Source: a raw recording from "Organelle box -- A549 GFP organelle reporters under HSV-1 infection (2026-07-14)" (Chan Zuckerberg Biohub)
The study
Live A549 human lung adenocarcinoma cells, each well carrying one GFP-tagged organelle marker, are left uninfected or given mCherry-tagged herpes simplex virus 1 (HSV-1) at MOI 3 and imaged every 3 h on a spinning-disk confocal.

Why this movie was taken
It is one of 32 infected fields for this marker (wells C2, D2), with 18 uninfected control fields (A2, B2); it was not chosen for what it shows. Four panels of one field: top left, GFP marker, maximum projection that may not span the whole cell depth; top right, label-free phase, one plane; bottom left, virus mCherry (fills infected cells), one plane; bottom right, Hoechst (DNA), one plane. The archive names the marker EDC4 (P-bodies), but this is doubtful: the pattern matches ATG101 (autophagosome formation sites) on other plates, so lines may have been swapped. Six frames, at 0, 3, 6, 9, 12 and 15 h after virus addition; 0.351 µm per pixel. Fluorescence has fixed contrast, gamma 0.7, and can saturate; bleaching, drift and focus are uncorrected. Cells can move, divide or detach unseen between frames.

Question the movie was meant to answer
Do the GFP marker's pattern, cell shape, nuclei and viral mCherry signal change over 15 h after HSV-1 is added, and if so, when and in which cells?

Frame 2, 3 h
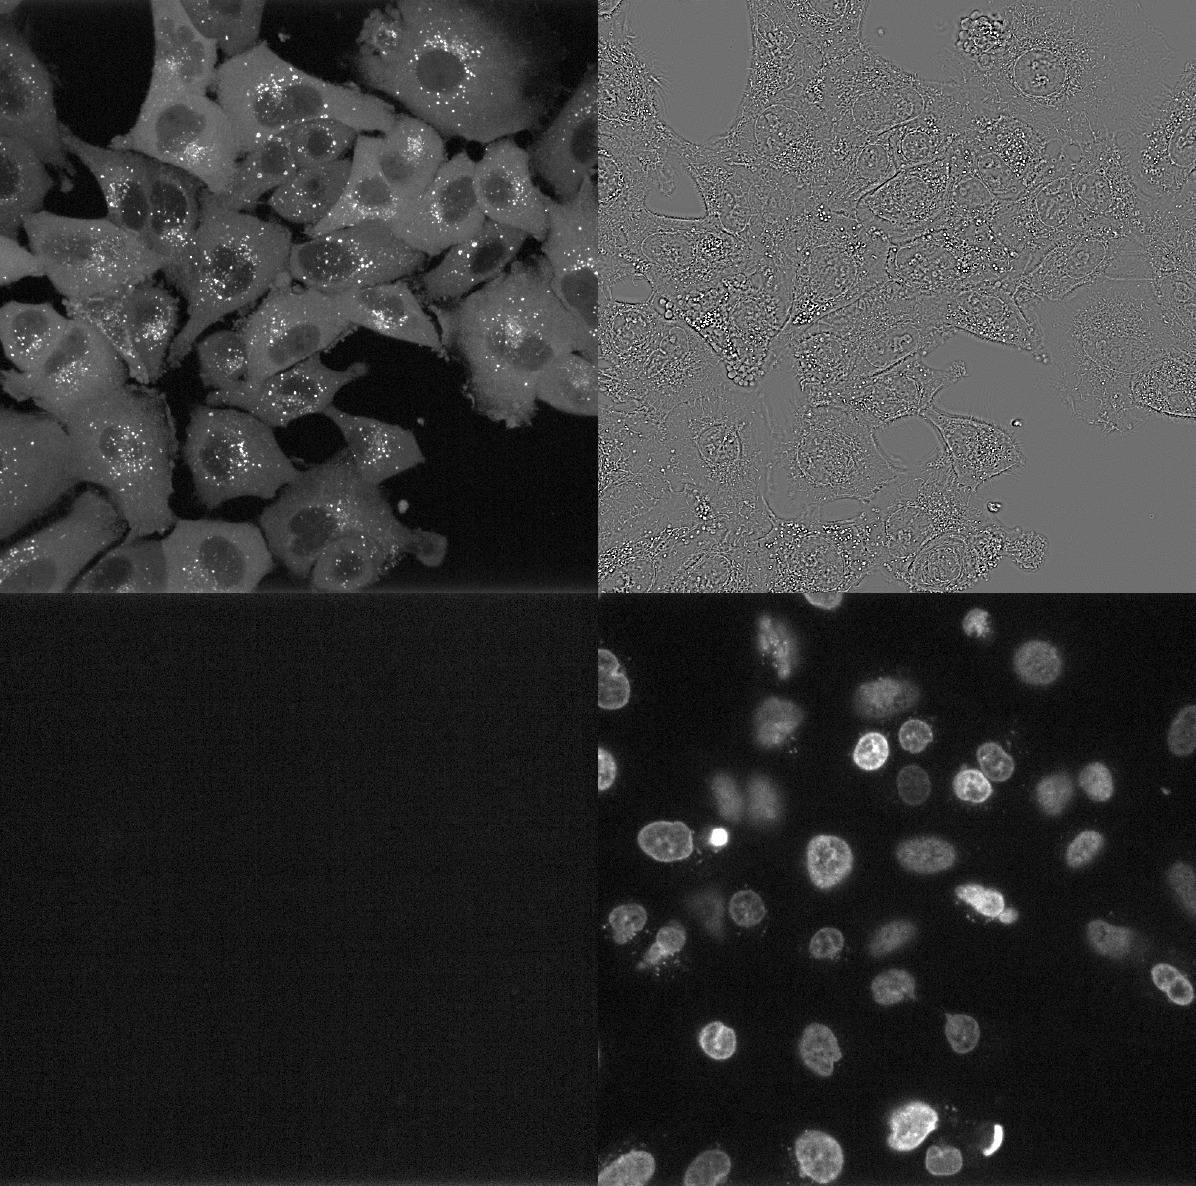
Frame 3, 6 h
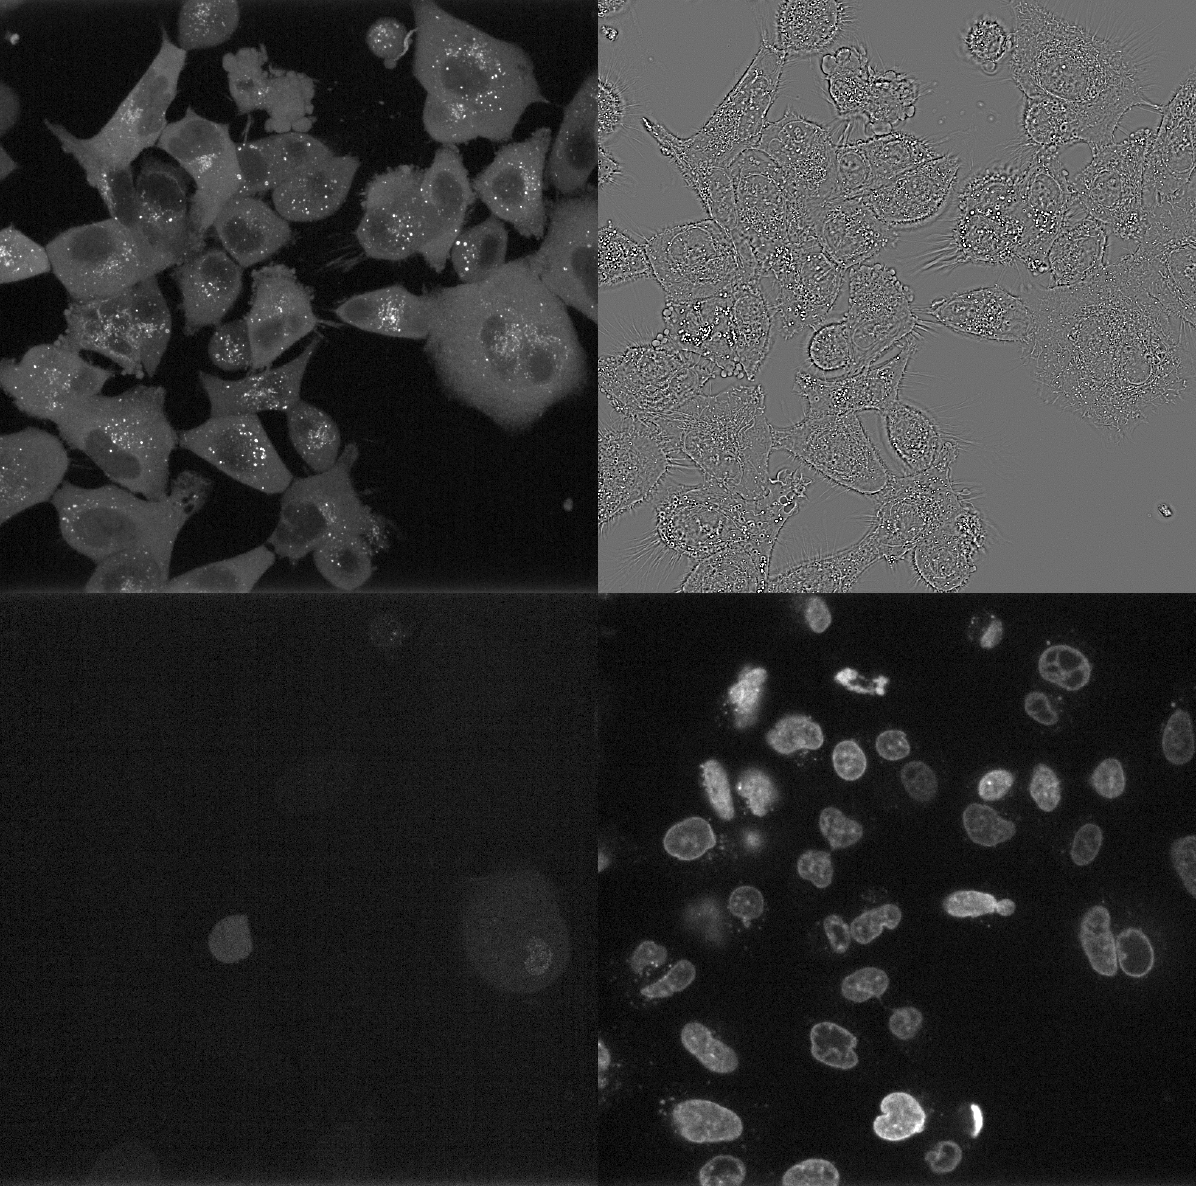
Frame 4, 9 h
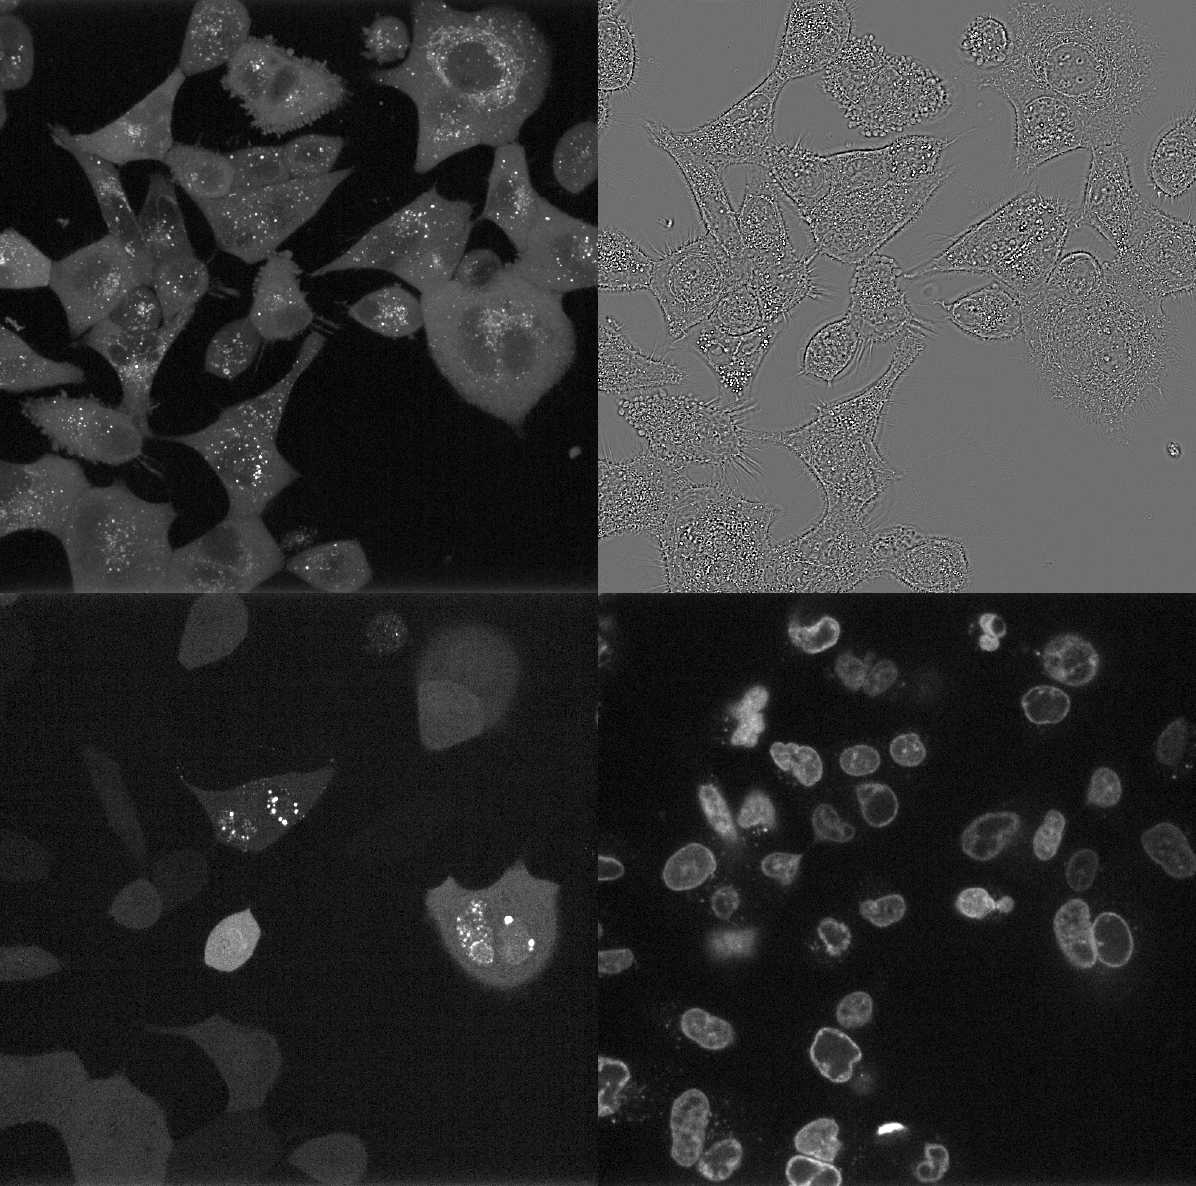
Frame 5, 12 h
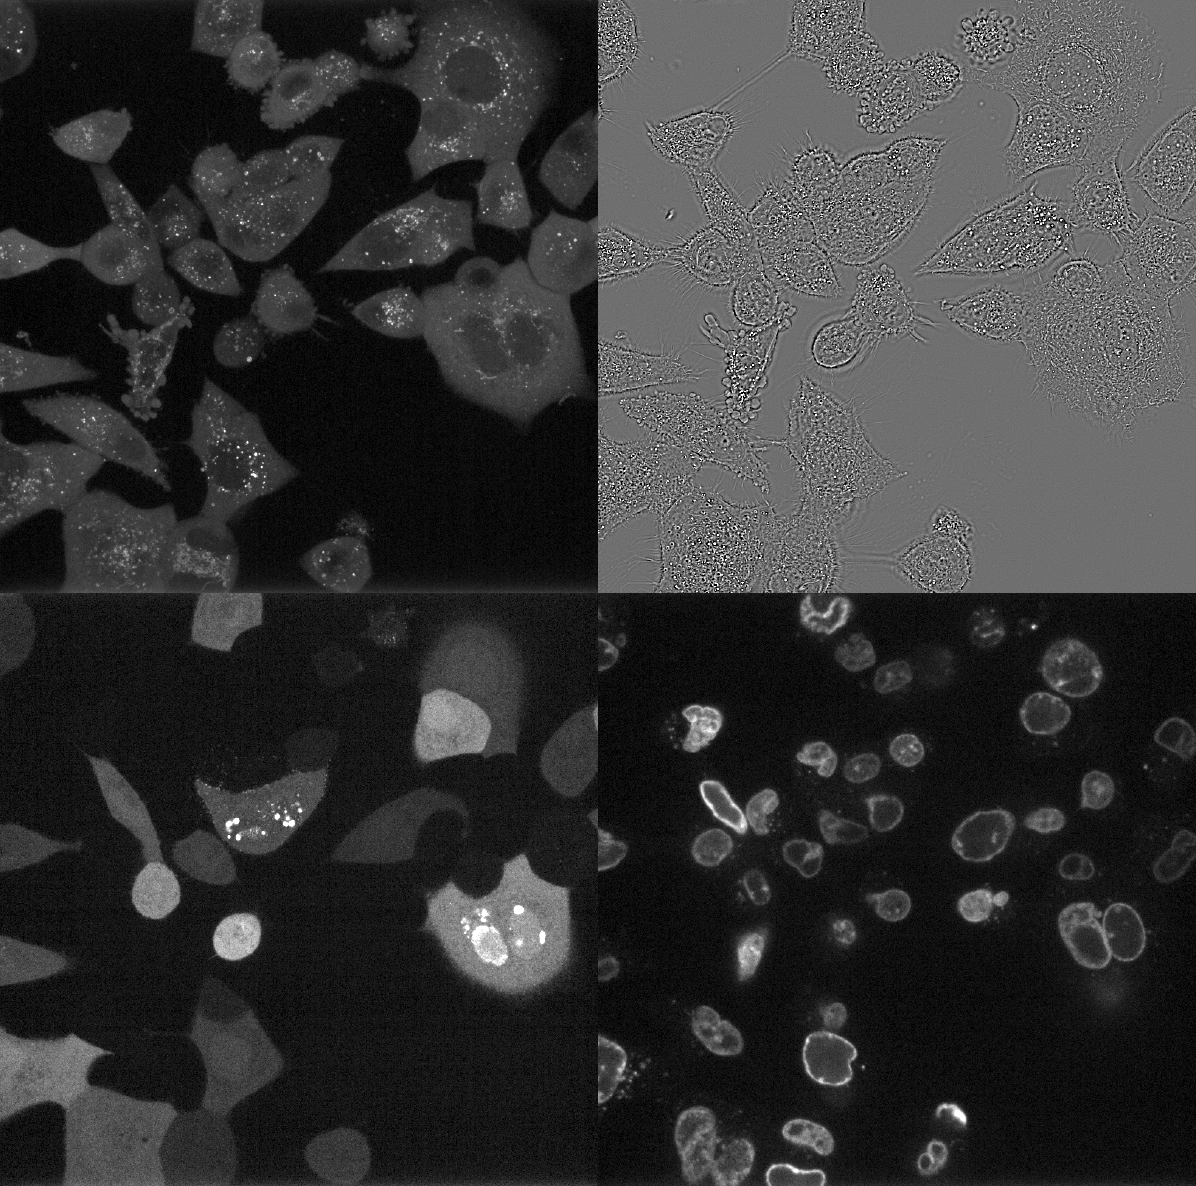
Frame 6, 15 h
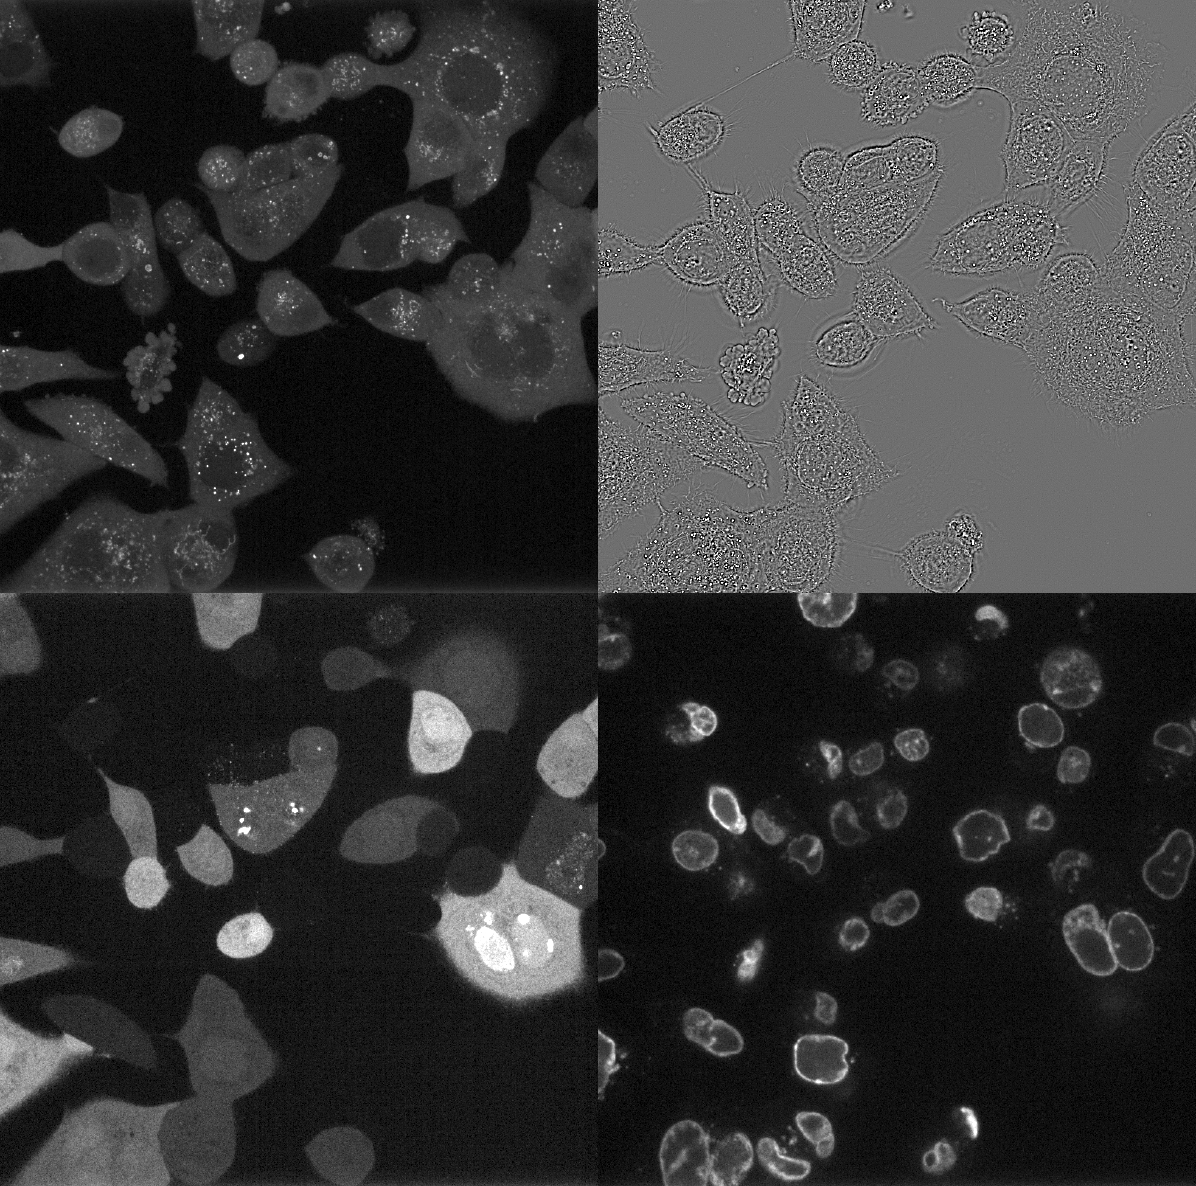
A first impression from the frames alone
Two nuclei in one cytoplasm follow different viral programmes. Seen: at 6 h one nucleus has stronger mCherry and a hollow Hoechst interior while its partner is still textured. At 9 h one nuclear region holds many small foci plus a ring-like mCherry body, and the other has only a few large foci. By 12 h the body has become a large, bright oval domain, retained at 15 h, with Hoechst reduced there. The nuclei appear to share translated viral protein, so the difference points to something local to each nucleus. Inference: the nuclei may have received different numbers of active genomes, or only one sustains replication compartments; the domain may be a replication or assembly site. Whether the cell was binucleate from the start or formed by fusion cannot be told, because the second nucleus is not clear before 6 h.

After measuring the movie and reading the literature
Two nuclei in one herpes-infected cell differ
In a herpes-infected cell with two nuclei, one nucleus lost its normal DNA pattern hours before its neighbour in the same cytoplasm; eight similar pairs, picked out by eye, suggest that fusion of two cells can produce this, but it is not proven for this cell.

At the right margin of this HSV-1 field, two nuclei share one mCherry-filled cytoplasm but look different. At 6 h the right nucleus has a hollow DNA stain and extra mCherry (Hoechst interior/rim 0.31; mCherry 1.92 times cytoplasm), while the left is textured (0.64; 1.11). At 9 h the left gains many small foci and a ring-like body that becomes a large oval with little Hoechst. The dark share of the left nucleus rises from 0.05 to 0.63 between 6 and 15 h; the right stays above 0.9. The first reader's description holds, for one cell. Both nuclear rims are sharp in the same single slice, so a focus artefact is unlikely; late mCherry is partly saturated.

'Different programmes' is less well supported than delay. Clearing of cell chromatin around a growing replication compartment is known HSV-1 biology (abstract), and the left nucleus seems to go through it later. That the oval is such a compartment is inference; no viral DNA or replication protein is stained.

The cause is untested. Fusion is my leading explanation (about 0.6): two separate cells lie at the site at 0 and 3 h, and the lower one's nucleus, already dark-centred, is gone when the hollow nucleus appears. But that cell could have left the frame, either cell might already have held two nuclei, and their equal GFP prevents a mixing test.

I found nine such pairs by eye in four infected fields, including this one. GFP mixing proves joining best in two of them: in D2_13, 772 and 318 become about 400 between 6 and 9 h. In five of nine, one cell had more mCherry before joining, and the hollower nucleus lay on its side in all five. In eight measured pairs the lagging/leading Hoechst ratio was 1.76-2.96, but the pairs were chosen for looking different. Of six followed, two evened out within 3 h. A bright body like the index cell's appeared in two of nine lagging nuclei.

Other results limit the fusion reading. In a single cell whose two nuclei came from division, they differed almost twofold at 12 h before both became hollow. A D2_13 cell with one visible nucleus at first also became half hollow without visible fusion. The measured D2_13 pair barely differed before fusing (1.25). Unequal genomes in a binucleate cell remain possible (about 0.3).

Nearest in print is the finding that HSV-1 onset differs by over 3 h between separate cells; HSV-1 fusion is also known. What is left as new is following unequal nuclei in one cytoplasm. One C2_1 nucleus stayed textured to 18 h despite mCherry foci, a hint, in one cell, of nucleus-local control. A blind count of all two-nucleus cells, with viral DNA staining, is needed.

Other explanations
1. Pre-existing binucleate cell, nuclei with different numbers of active genomes (reader's idea), about 0.3. For: no fusion frame for the index cell; D2_13 x270,y490 differs without visible fusion; one C2_8 cell whose nuclei came from a recent division also differed, 1.5-fold at 9 h, 1.9-fold at 12 h (0.27, 0.51) and 1.3-fold at 15 h, as much at 12 h as the weaker fused pairs. So fused and sister nuclei are NOT separated by these data (n=1 sister pair, loose ellipses). Against: two separate cells at the site at 0-3 h.
2. Overlapping cells, <0.05: mCherry and GFP are continuous with no boundary.
3. Focal plane, <0.05 for the index cell (sharp rims). It may contribute in others: in C2_1 x215,y430 the leading nucleus looked textured again at 18 h.
4. Different lasting programmes rather than delay, about 0.15; may combine with 1 or the main explanation. For: C2_1 x420,y150 textured nucleus did not hollow, 0.79 at 9 h and 0.83 at 15 h, and still textured by eye at 18 h, 1 of 6 followed pairs. Against: L clears partly, and 2 of 6 pairs evened out.
5. Saturation or bleaching: alters late mCherry ratios only.

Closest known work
Nearest opened: PMC5671993: mCherry-NLS HSV-1 in Vero cells, MOI 5; onset differs by more than 3 h among cells, and the authors place the main source of variation in virus-host interactions within the nucleus. Same: asynchrony at similar MOI. Differs: separate cells. Left as new: following two nuclei in one cytoplasm over time.
PMC6570482 (opened): single-cell ICP4 stages and high cell-to-cell variation; per cell, not per nucleus.
PMC5962101 (opened): HSV-1 syncytia in drug-treated wild-type infection; counts nuclei, not their viral stage.
PMC8537622 (opened): HSV syncytia often hold no more than 10 nuclei; no passage on asynchronous nuclei matched.
PMC5473834 (abstract only): large replication compartment and marginal chromatin in HSV-1, which explains the hollow Hoechst look.
PMC5138200 (abstract only): a limited number of genomes start expression per cell.
PMC7948757 and PMC9147375 (opened): infection staging and compartment biophysics; passages returned did not address this.
PMC10522339 (opened): none of the terms searched matched.
Recalled lead, not found and not read: de Bruyn Kops and Knipe 1994, on similar replication patterns in sister nuclei of binucleate cells.

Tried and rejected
Automatic splitting failed for touching nuclei (a check crashed; a check outlines for the index cell at 9-15 h are wrong), so hand-set ellipses were used; several in a check fit loosely, including the sister pair and D2_13. Global drift estimates disagreed between channels and were not used. An automatic search for bright mCherry domains picked up cell edges, so how often the bright body occurs is known only by eye: 2 of 9 lagging nuclei (index, C2_1 x215,y430). Integrated Hoechst could not assign nuclei to parent cells because focus changed. In C2_1 x215,y430 the two nuclei did not differ in mCherry at 12 h (1.46 and 1.46). Not run: a blind count of all two-nucleus cells, fusion counts in controls, pre-fusion Hoechst in every pair.

